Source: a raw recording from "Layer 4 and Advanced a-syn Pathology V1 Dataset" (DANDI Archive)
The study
Alpha-synuclein preformed fibrils, which seed Lewy-like aggregates, were injected into mouse primary visual cortex (V1), and neuronal calcium was imaged there in living mice: layer 4 at 3-6 months after injection, and Thy1-jRGECO1a mice at 11-13 months.

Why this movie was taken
It is one of many recordings collected to follow neuronal activity at an advanced stage. It is a spontaneous activity run in Thy1-jRGECO1a mouse 1214, 11 months after injection; the file does not say whether this mouse got fibrils or was a control. Two-photon imaging of jRGECO1a, a red calcium indicator in excitatory neurons that brightens when they fire; it does not label aggregates. Left: fluorescence, fixed contrast. Right: same field, rise above each pixel's 30th percentile in this clip (dF/F), black 0% to white +99%; fine speckle is noise and embossed edges are tissue motion. The clip runs 0 to 59.6 s in 150 frames, about 0.4 s apart, each averaging 4 raw frames (2070-2669 of 3000, 10 per second), so brief events are blurred. Frames were rigidly aligned (shifts up to 7 px) and smoothed in space and time; bleaching was not corrected. Scale not recorded; the picture may be rotated or mirrored. The clip was not chosen for its content and may be uneventful.

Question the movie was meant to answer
Which cells in this field, if any, change in calcium signal during the spontaneous run, when, and are any changes shared between cells?

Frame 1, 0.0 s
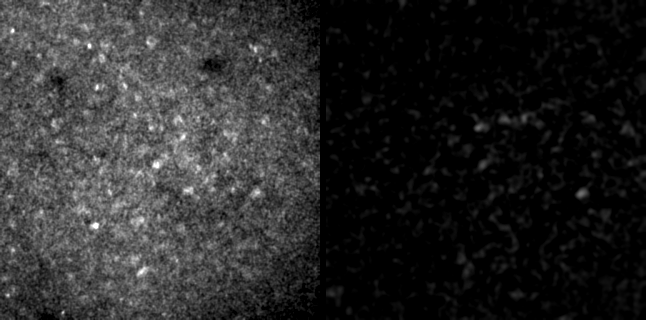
This is a patch of visual cortex in a living mouse, where Thy1-driven jRGECO1a fills excitatory neurons and the fine mesh of dendrites and axons between them. When such a neuron fires, voltage-gated channels admit calcium and the indicator binds it and brightens quickly. Once firing stops, pumps clear the calcium: in mouse V1, half the response is lost in about 0.1-0.2 s in Thy1-jRGECO1a lines [PMC6181368] and about 0.4 s after viral expression [PMC4846379]. With 0.4 s averaged frames, a signal lasting much beyond a second therefore implies continued spiking or slow clearance. With no stimulus, firing comes from recurrent cortical input and shifts with arousal, so cells may act singly or together. In other work, cortical alpha-synuclein pathology raised spontaneous activity and synchrony [PMC8643497], but this animal's treatment is unknown and aggregates are unlabelled.

The network looks mostly quiet now. Diffuse neuropil signal carries scattered bright bodies, probably somata and some thick processes, while two dark gaps are likely blood vessels. One compact bright body, off to one side of the field, also stands moderately above its own baseline in dF/F, so its calcium is probably raised. A few bodies near the centre are weakly raised, too close to noise to call co-active. Another very bright body shows almost no rise: resting brightness reflects indicator content as well as calcium, and jRGECO1a is known to accumulate in lysosomes. One frame cannot show whether any elevation is starting or fading.

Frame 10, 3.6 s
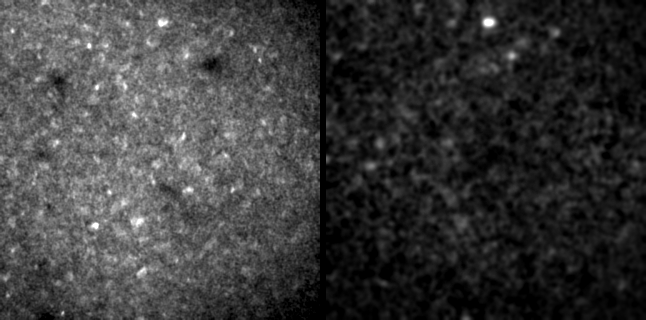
The network moves from a quiet spell into a shared rise in activity. The side body flagged at 0.0 s has lost its signal by 0.8 s, which fits the tail of a calcium transient, and little stands out until 2.4 s. By 3.2 s one probable soma near the field's edge has brightened, and at 3.6 s it is much brighter still, so calcium is entering faster than it is cleared, probably during a burst of spikes. A smaller body between it and the nearby vessel brightens mainly at 3.6 s, while a few on the opposite flank rise weakly, one already fading, so the cells share a window but not exact timing.

The neuropil between them also lifts weakly across most of the field from 3.2 s. Common synaptic drive, perhaps an arousal shift, would explain this, since neuropil pools many axons and dendrites. A small focus shift could also contribute to the diffuse part, but would less easily explain the strong, continuing rise in one soma.

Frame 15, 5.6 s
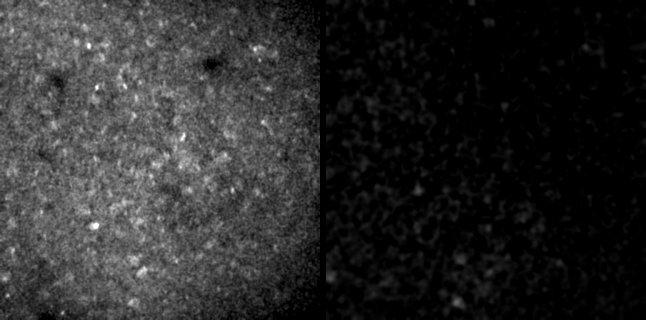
The shared active spell runs its course, with neurons joining in sequence rather than all at once. The edge soma holds its high calcium through 4.4 s, falls sharply by 4.8 s and is nearly at baseline by 5.6 s, while its smaller neighbour by the vessel peaks at 4.0 s and fades. A small cluster on the far flank joins at 4.0 s, is clearest at 4.4 s and declines by 4.8 s; a central body is weakly raised at 4.8-5.2 s. Staggered peaks within about two seconds suggest loosely shared drive, after which pumps and exchangers probably clear the calcium.

Neuropil falls in step across the field and by 5.6 s is back at its level from before the spell, as expected if the common synaptic drive has ended. The edge soma's drop is also within the speed of jRGECO1a. Some steadily bright bodies dim while others sharpen, so a slight shift in depth may add to the change, but it is not needed to explain it.

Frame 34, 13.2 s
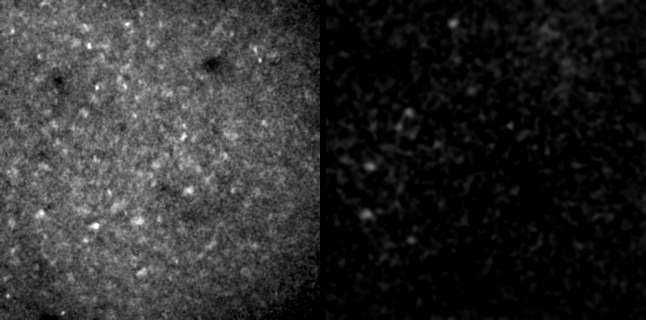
After the shared spell, the network returns to sparse firing, with different small sets of neurons taking turns. Few cells stand out at 6.8 s; by 8.0 s a probable soma at the field's edge and another further in have raised calcium, and both have faded by 9.6 s. The strongest event is a soma beside the larger vessel: weakly raised from 7.2 s, it climbs steeply at 8.4 s, peaks near the top of the dF/F range at 8.8 s and falls by half within about a second, as after a spike burst. A compact soma near the opposite border overlaps it, rising from 8.4 s, peaking at about two thirds of the range at 9.6-10.0 s and leaving only a trace at 10.8 s. It was weakly raised at 5.6 s, so it may be active repeatedly. Several weaker bodies on the vessel side are raised at 9.6 s. At 12.8-13.2 s a new loose group brightens, mostly along one flank, possibly through shared input.

Both strong somata stand out against low neuropil, and their peaks are about a second apart, so local or cell-specific drive is more likely than field-wide excitation. The deeper neuropil dip at 10.8 s could mean less synaptic activity or slight tissue movement.

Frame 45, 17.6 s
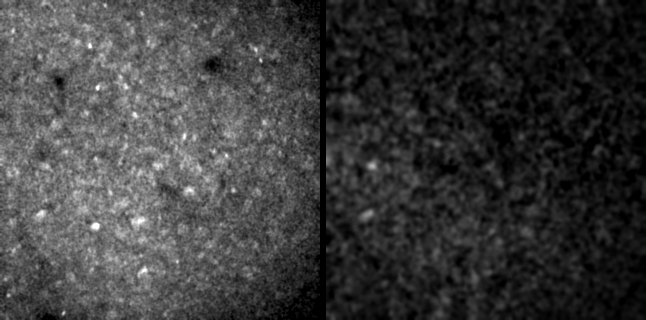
The network goes quiet, then neuropil signal returns broadly, with the same two flank bodies as at 13.2 s raised again. Both have lost most of their rise by 14.0 s. The one nearer the middle of that flank is raised again at about 30% at 14.4-15.2 s, while the other stays near baseline until neuropil lifts; both climb from 16.8 s and stand out at 17.6 s. At 16.0 s most of the field sits at or below baseline; neuropil then lifts widely at 16.8 s and, by 17.6 s, most strongly on the side of these two bodies. Renewed synaptic drive to a local group could explain this, and their joint return after separate behaviour in between makes shared input a little more plausible.

Tissue movement is a possible alternative. The lower flank body is hard to see in raw fluorescence between its two appearances. However, the background structure at 13.2 and 17.6 s is no more alike than at times in between, so a return to one particular depth is not evident. A ring-like probable soma near the opposite border, raised at 13.6-14.8 s and gone by 16.4 s, could simply have had its own transient.

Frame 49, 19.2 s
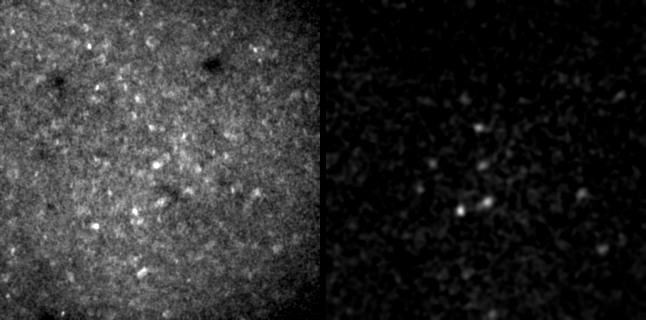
Activity, or the depth being sampled, passes from the flank to a scattered group of central neurons as the diffuse neuropil signal collapses. The upper flank body is strongest at 18.0 s, alongside the broad neuropil rise, while the lower one is already fading; both are lost by 18.8 s. Two compact central bodies, probably somata, then take over. One is clear at 18.4 s and peaks near 18.8 s; the other is faint at 18.4 s, strong at 18.8 s and still high at 19.2 s. Several weaker bodies emerge with them across the centre and opposite flank.

Shared synaptic drive followed by spiking and a quieter network could produce this order. Depth movement fits at least as well: many bodies sharpen in raw fluorescence while the lower flank body disappears, and the vessel on that side becomes less distinct. The staggered peaks of the central pair favour some real calcium entry, but the wider group's near-simultaneous appearance is weak evidence of synchrony.

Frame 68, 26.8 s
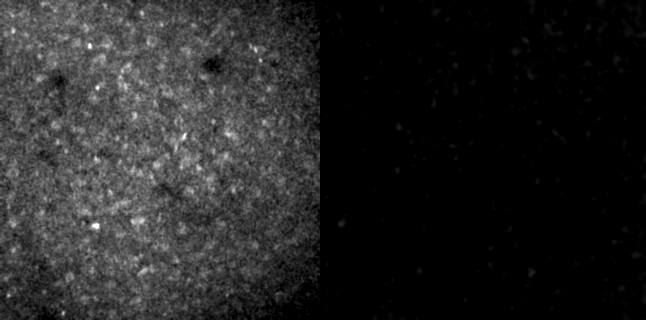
The network returns to sparse firing by single cells, then falls nearly silent. The central pair from 19.2 s has faded by 20.4 s. One soma-like body near it, raised at 19.2 s and low at 20.4 s, rises again from 21.6 s and reaches about two thirds of the range at 22.0 s together with a smaller central body. The background structure also briefly resembles that at 19.2 s, so this repeat may partly be the same depth returning; the earlier pair does not return to strength with it. Another cell near the field's edge peaks at 22.8 s and is still clear at 23.2 s. The clearest event is a soma beside the earlier pair but distinct from it: faint at 23.2 s, at the top of the range by 24.0-24.4 s, a trace at 25.6 s and gone by 26.8 s. That rise and decay fit a spike burst followed by calcium clearance. A body near the lower border shares the window at about half that strength, so the drive is sparse but perhaps not confined to one cell.

A bright elongated body dims from 22.8 s as the tissue leaves that brief depth. It stays dim while the soma rises and fades, so movement alone explains this transient poorly. Neuropil lifts gradually to a small peak near 25.2 s, then drops almost everywhere by 26.8 s, through reduced synaptic activity, movement or both.

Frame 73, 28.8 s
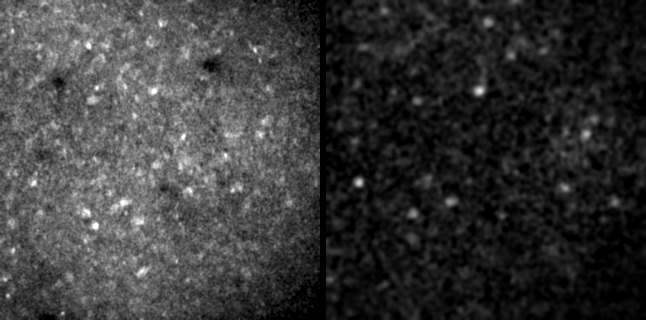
The network comes out of its near-silence as activity spreads across the field, with neurons joining in sequence. Neuropil lifts first on the side of the larger vessel at 27.2 s. A small group of probable somata there follows at 27.6 s; the strongest, beyond that vessel, holds through 28.0 s and then fades. By 28.4 s a different set is rising, led by a soma between the two vessels and another near the opposite border. Both are much stronger at 28.8 s, so calcium is probably still entering during ongoing spiking. A thin streak running from the first rises with it, possibly its dendrite.

Shared drive recruiting successive groups would explain the shared window and the widening neuropil rise. Depth movement remains a strong rival: many bodies sharpen in raw fluorescence at 28.4-28.8 s, and one raised body gives way to a separate neighbour nearby. The continued climb of the two strongest somata is better evidence of firing than the group's joint appearance.

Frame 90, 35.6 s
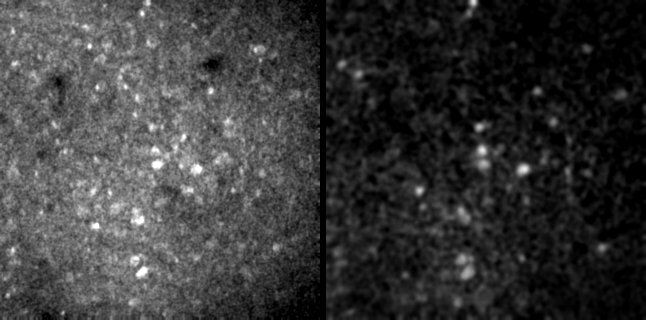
Activity passes from single cells back to a growing central group, with a near-silent spell between. The 28.8 s group is gone by 30.0 s, when one lower-central probable soma is bright and an adjacent pair nearer the border is raised. The field's background structure changes clearly at about 29.2-29.6 s and then stays similar, so the tissue has probably settled at a new depth and part of this handover comes from that step. The single soma has lost nearly all its signal by 31.2 s while the structure holds, so its decay is better evidence of calcium clearance. One member of the pair stays high through 32.0 s while its partner fades and neuropil is low, suggesting cell-specific, probably repeated, spiking; it then falls by 32.8 s.

A central soma rises strongly at 33.2-33.6 s, a touching neighbour joins by 34.4 s, and a third nearby, faint at 34.4 s, is strong at 35.6 s as neuropil lifts and scattered cells join. Local shared drive could recruit them in this order. The structure barely changes through these rises, and the first soma had stayed low for about two seconds at this depth before climbing, so they are good evidence of firing.

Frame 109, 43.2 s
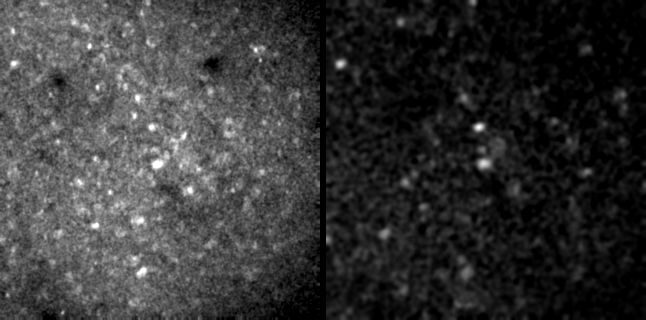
Activity narrows from a field-wide spell to one persistently active central soma, with neighbours joining briefly. Neuropil is broadly raised at 36.8 s, when that soma, already raised since about 33 s, reaches the top of the dF/F range and an adjoining cell brightens beside it; neuropil then falls by 38.0 s. The soma stays raised throughout but not evenly: it eases to about two thirds at 38.4 s, recovers by 39.2 s, is high again at 40.8-42.0 s, dips to just over half at 42.8 s and is climbing again at 43.2 s. Since jRGECO1a loses half its signal in well under a second, one burst cannot explain this; repeated spiking probably keeps readmitting calcium. Different neighbours appear at 38.0 and 40.8 s, each fading within about a second, while a soma farther along the central group climbs gradually from 38.4 to 42.0 s. Neuropil stays modest, so local or cell-specific drive fits better than field-wide excitation.

The background structure hardly changes over this interval, so a depth change explains these fluctuations poorly. The soma beside the original touching pair also fades in steps from 36.0 to 37.6 s, as expected of calcium clearance. A held depth could still lift the apparent baseline of the central soma and of several other bodies that stay raised with it.

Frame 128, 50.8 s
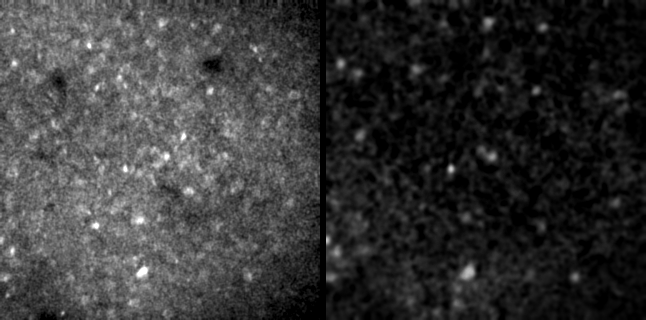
The persistent central activity ends and passes to other cells, in step with a shift of the tissue. The larger central soma, recovering at 43.2 s, is high from 43.6 s through 47.2 s with small dips, so repeated spiking probably continues; the smaller body beside it also stays raised. At 46.4-47.2 s neuropil lifts modestly and several cells join, including a ring-like probable soma near the border, suggesting brief shared drive. The larger soma then falls from 47.6 s and is low by 48.4 s, while the smaller one is fading. An immediate neighbour becomes strongest at 48.4-49.2 s, then declines to about half by 50.8 s. Several cells near the opposite border are raised together at 48.8-50.0 s, mostly fading by 50.8 s.

The background structure, stable for nearly twenty seconds, changes at about 48 s, exactly at this handover, so the loss of the long-lasting bodies and the sudden appearance of others cannot be read cleanly as firing. The bright elongated body also rises at 48.4 s and stays high to 50.4 s. At 50.0-50.4 s the whole field also shifts sideways while neuropil lifts about as much as at 47 s and another small central body brightens; movement of the animal with a burst of shared drive, or movement alone, could produce this.

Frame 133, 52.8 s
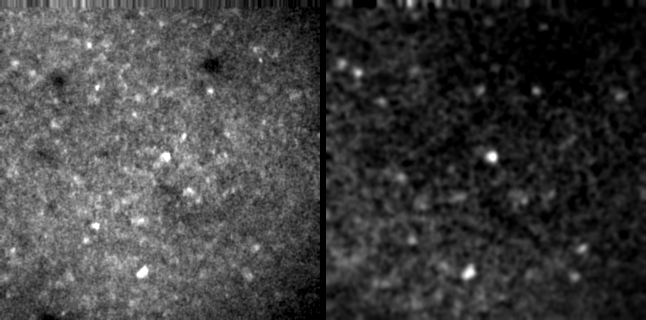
One central soma fires strongly while most of the surrounding network is quiet, so calcium enters it during a spike burst, probably from cell-specific or very local drive. It is only moderately raised at 50.8-51.2 s, climbs steeply at 51.6 s, reaches the top of the dF/F range at 52.0-52.4 s and eases slightly by 52.8 s. It is probably the neighbour that fired at 48.4 s, which would make it repeatedly active. The dimmer body touching it is lost by 52.0 s, and a small body nearby fades by 51.6 s, so neither shares the burst. The elongated body near the lower border does climb over the same interval, from about 65% to 90%, but more slowly and peaking later. Neuropil lifts, most on the lower flank, only at 52.8 s, with a few weak bodies.

The tissue also moves: the field is displaced sideways from 52.0 s. The soma's steep rise mostly precedes that displacement and far exceeds its immediate neighbours' changes, favouring real firing. The late neuropil lift and the elongated body's climb are less certain.

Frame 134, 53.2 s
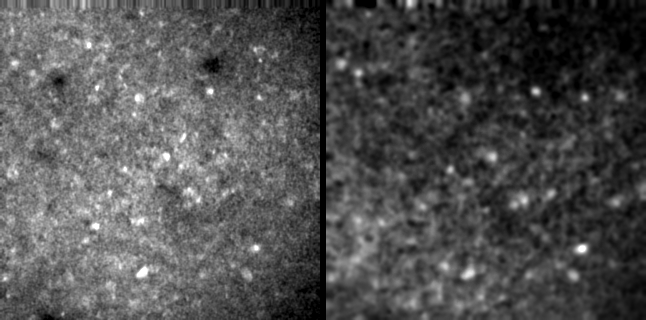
Activity passes from the single central soma to the wider network. That soma loses about a quarter of its rise in one 0.4 s step, and closer to half once the climbing neuropil around it is allowed for, so its burst has probably ended and calcium is being cleared; this is within the normal decay speed of jRGECO1a. Meanwhile neuropil lifts across the whole field, nearly doubling and strongest along the lower flank, extending the lift at 52.8 s. A soma near the opposite border, moderately raised before, reaches the top of the dF/F range. Several small bodies join, including one near the central soma and one beside the elongated body. Renewed shared synaptic drive would explain this, with the border soma probably spiking hardest.

Movement is a strong rival: the sideways displacement of the field is now the largest of the clip so far, and its background structure is departing from the preceding frames, so a change of depth is probable too. One body below the vessels sharpens markedly in raw fluorescence with only a weak dF/F rise, while others fade. The border soma's increase well exceeds the surrounding neuropil's, which favours real firing there. Animal movement and a surge of cortical drive can occur together, so the two readings are not exclusive.

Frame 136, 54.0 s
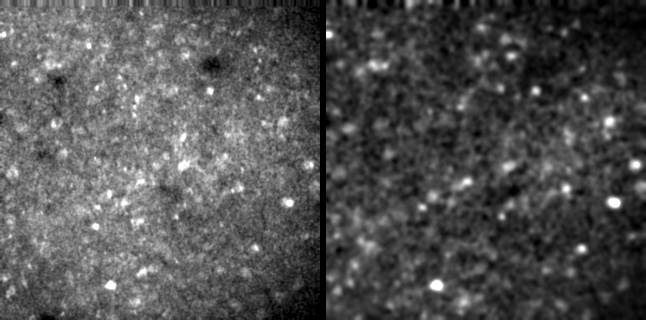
The shared spell reaches its height at 53.6 s, when neuropil rises across every part of the field to about 28% above baseline, the strongest so far, and begins to subside by 54.0 s. Dozens of bodies brighten with it. Two somata, one near the opposite border and one low in the field beside the elongated body, reach the top of the dF/F range by 53.6 s and hold there, and two others along that border climb through both steps, so calcium may be entering all four during shared drive. The previously strongest border soma also stays at the top at 53.6 s and has only begun to ease by 54.0 s. The central soma has lost most of its remaining rise by 53.6 s. By 54.0 s neuropil eases most on the lower flank and holds near the larger vessel.

So large and simultaneous a rise fits strong common synaptic input, perhaps with arousal, since neuropil pools many axons and dendrites. But the field is at its most displaced, and a change in imaging depth probably adds to the swap: the elongated body dims sharply while its neighbour appears, and central bodies are replaced by others close by. Small bodies beside the larger vessel are raised before and after the peak, making their calcium signal less dependent on this shift.

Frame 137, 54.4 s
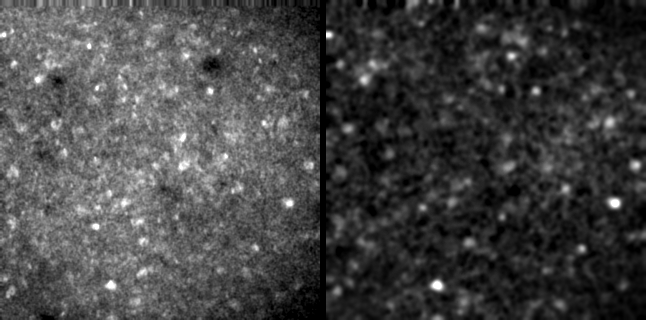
The shared spell subsides, leaving two strongly active somata in a quieter network. Neuropil falls across much of the field, most clearly on the lower flank, and a short row of central bodies loses most of its rise, which fits weaker synaptic drive and calcium clearance. The border soma and the low soma beside the elongated body both stay near the top of the dF/F range. Continued spiking or slow decay from a large burst could hold them there, and the display ceiling may hide a small decline. The two other border cells that had climbed with them now weaken, so the four share an onset window but not a duration.

Movement still contributes: a body beside the smaller vessel and another above the elongated body appear in raw fluorescence as nearby bodies dim. Both rise only moderately in dF/F, so new firing is uncertain. Of the two bodies beside the larger vessel, one holds its signal and the other eases.

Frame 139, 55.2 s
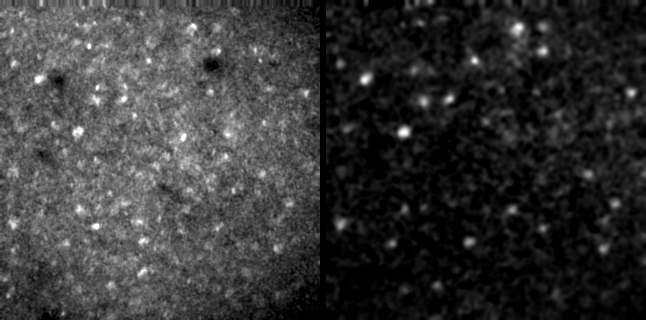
The shared burst ends and activity passes to a new scattered group, mostly on the side of the vessels, while the rest of the network quiets. The border soma and the low soma beside the elongated body both begin to fall at 54.8 s; by 55.2 s the low one is down to a third and the border one to about half, so spiking has probably stopped in both and calcium is being cleared at the pace jRGECO1a allows. Neuropil sinks with them, most deeply on the lower flank. A soma below the smaller vessel, weak at 54.4 s, is moderate at 54.8 s and near the top of the range at 55.2 s, probably from a spike burst. Several cells near the larger vessel and between the two vessels strengthen too. The body beside the smaller vessel peaks at 54.8 s, making the firing I called uncertain more plausible.

Low neuropil argues against field-wide drive. However, some bodies sharpen in raw fluorescence as others dim, and the background structure is still changing, so a depth shift may create part of this swap.

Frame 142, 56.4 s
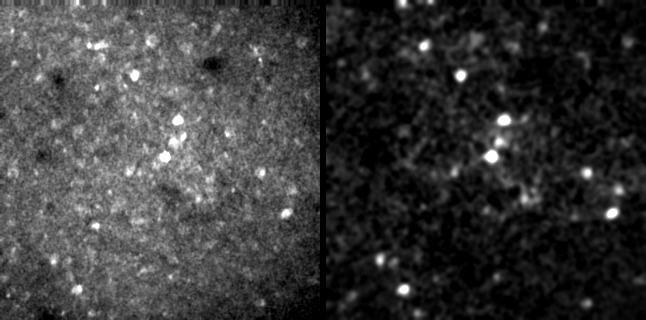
Activity passes from the cells around the vessels to a central cluster, probably through local shared drive. A small neuropil patch at the centre lifts at 55.6 s, along with a moderate rise in one central soma, in the same place as the one that fired at 48.4 and 52.0 s, so probably the same repeatedly active neuron. By 56.0 s that soma reaches the top of the dF/F range, and a second strong soma and a weaker one between them join; all three hold at 56.4 s. One soma between the vessels, one near the opposite border and one on the lower flank follow similar timing, so spiking probably keeps calcium high in all of them. The soma below the smaller vessel stays strong through 55.6 s, then drops steeply, consistent with the end of its burst and calcium clearance.

Depth movement probably contributes: the background structure changes until about 56 s, as many bodies switch. The early rises at 55.6 s, and the hold at 56.4 s once the field steadies, favour real firing in some cells; the near-simultaneous steps at 56.0 s are weaker evidence of synchrony.

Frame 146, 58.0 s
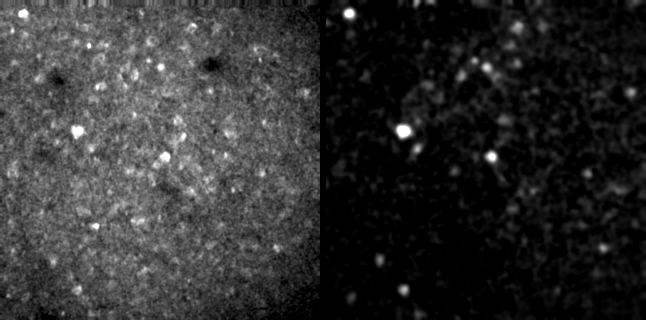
The central group winds down cell by cell while a new burst fires below the smaller vessel, so the shared window at 56.0-56.4 s breaks into separate time courses. The upper central soma starts to lose signal by 57.2 s and is only faintly raised at 58.0 s. Its lower partner stays near the top of the range through 58.0 s, about two seconds after reaching it, so it probably kept spiking longer. The soma between the vessels and the lower-flank pair also decline over several steps, consistent with calcium clearance.

The soma below the smaller vessel, which fired at 55.2 s, climbs from weak at 56.4 s to the top of the dF/F range by 57.6 s, probably from a second spike burst, and a small body beside it rises too. A corner soma appears strongly at 56.8 s and holds. Neuropil meanwhile sinks, most deeply on the lower flank, so local drive is likelier than field-wide excitation.

The background structure is now fairly steady, so depth drift probably adds little here. With the cells' unequal decays, this makes neuronal activity the better explanation.

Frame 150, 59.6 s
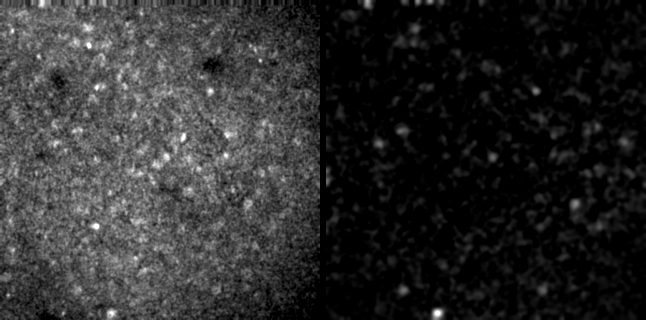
The network winds down toward quiet as the soma below the smaller vessel, the lower central soma and the corner soma clear their calcium. The first stays intense through 58.4 s, then falls by half in about 0.7 s, close to what averaging and jRGECO1a allow for a burst that simply stops. The corner soma is gone over about a second from 58.4 s. The central soma declines at every step and takes about 1.5 s to halve, slower than the indicator, so its spiking probably tapers off or it had more calcium to clear; a thin streak running from it, possibly its dendrite, fades too. Neuropil stays low, so little field-wide drive remains.

A few cells still take turns: a neighbour of the soma below the smaller vessel and one at the opposite border are raised at 58.8-59.2 s, then fade, while a soma at the lower edge climbs from 58.8 s and is strongest at 59.6 s.

The background structure stays steady, so depth drift explains these fades poorly. Overall, the clip supports sparse, sometimes repeated firing with loosely shared windows, but tissue movement at several of the group changes leaves exact synchrony unproven.

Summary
In this cortex (behavioural state not recorded), excitatory neurons fire, admit calcium and brighten jRGECO1a, then clear the calcium; isolated events halve within about a second, much of it the averaging of the frames. Activity was mostly sparse, with small, changing sets of cells taking turns. Broader spells, when neuropil also rose, came at about 3.2-4.8, 16.8-18.8, 28.8-30.0, 34-37.6, 46.4-48, 50.0-50.4 and 52.8-54.4 s. The last was by far the strongest: neuropil peaked at 53.6 s at about 28% above baseline, against 14% or less before, and dozens of bodies brightened together. Cells in the other spells usually joined in sequence and left separately.

Between spells, single somata fired strongly in quiet neuropil, at 8.8, 24.0-24.4 and 51.6-52.4 s. One central soma stayed raised from about 33 to 47 s, probably through repeated spiking. Its neighbour fired at 48.4, 52.0 and 56.0 s. A central cluster was active at 56.0-56.4 s and a soma below the smaller vessel at 55.2 and 57.6-58.4 s. By 59.6 s the network was quiet, apart from one lower-edge soma.

The tissue also moved. Background structure changed clearly at about 29.2-29.6 and 48 s, with a stable view between, and again around 50 and 53-56 s, when the field was also displaced sideways.

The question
The movie answers partly. Many probable somata change. The best-supported events are the solitary transients at 8.8, 24.0-24.4 and 51.6-52.4 s, the repeated rises and dips of the central soma while the view was stable (36-47 s), and the unequal decays at 57-59.6 s, when structure was again steady.

Some changes share windows: the central pair at 18.8-19.2 s, the central cluster at 56.0-56.4 s, and the field-wide spell at 53.2-54.4 s, including the border and low somata. The last is the largest shared change and the least certain in its cells, because it coincides with the greatest displacement. Neuropil lifts of up to about 14% also occur in another run of this mouse with almost no sideways movement, so spells of that size do not need such movement, but the 28% one may include it. Exact synchrony remains unproven. Nothing here shows an effect of alpha-synuclein, as treatment is unknown.

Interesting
1. The central soma stays raised for about 14 s. At the same depth it had sat at only about a quarter of the display range for two seconds beforehand, and later it swung between about 56% and the top of the range, so sustained firing in repeated bursts is likelier than a held depth or one slowly cleared load. I am fairly confident that it fired repeatedly, less so about when it stopped, since its fall meets the 48 s shift. Volumetric imaging with a calcium-independent reference label, plus targeted electrical recording, would settle this.

2. Somatic and neuropil activity often separate: the 51.6-52.4 s burst precedes the wider lift at 52.8-53.6 s. The cell could be driven locally, or join early in an event linked to the animal moving, since the field starts to shift at 52.0 s. The same cell fires about every 4 s, so this one order may be chance. Event-triggered averages over many motion-corrected recordings, with pupil and running measurements, would test it.

3. One compact body below the field's middle stays bright throughout, with dF/F near zero and never above about 20%, even across the depth shifts. It could be a silent cell, indicator trapped in lysosomes or age-related lipofuscin. I am confident of its steadiness, not its identity. Spectral imaging and LAMP1 staining of the same site would distinguish these.

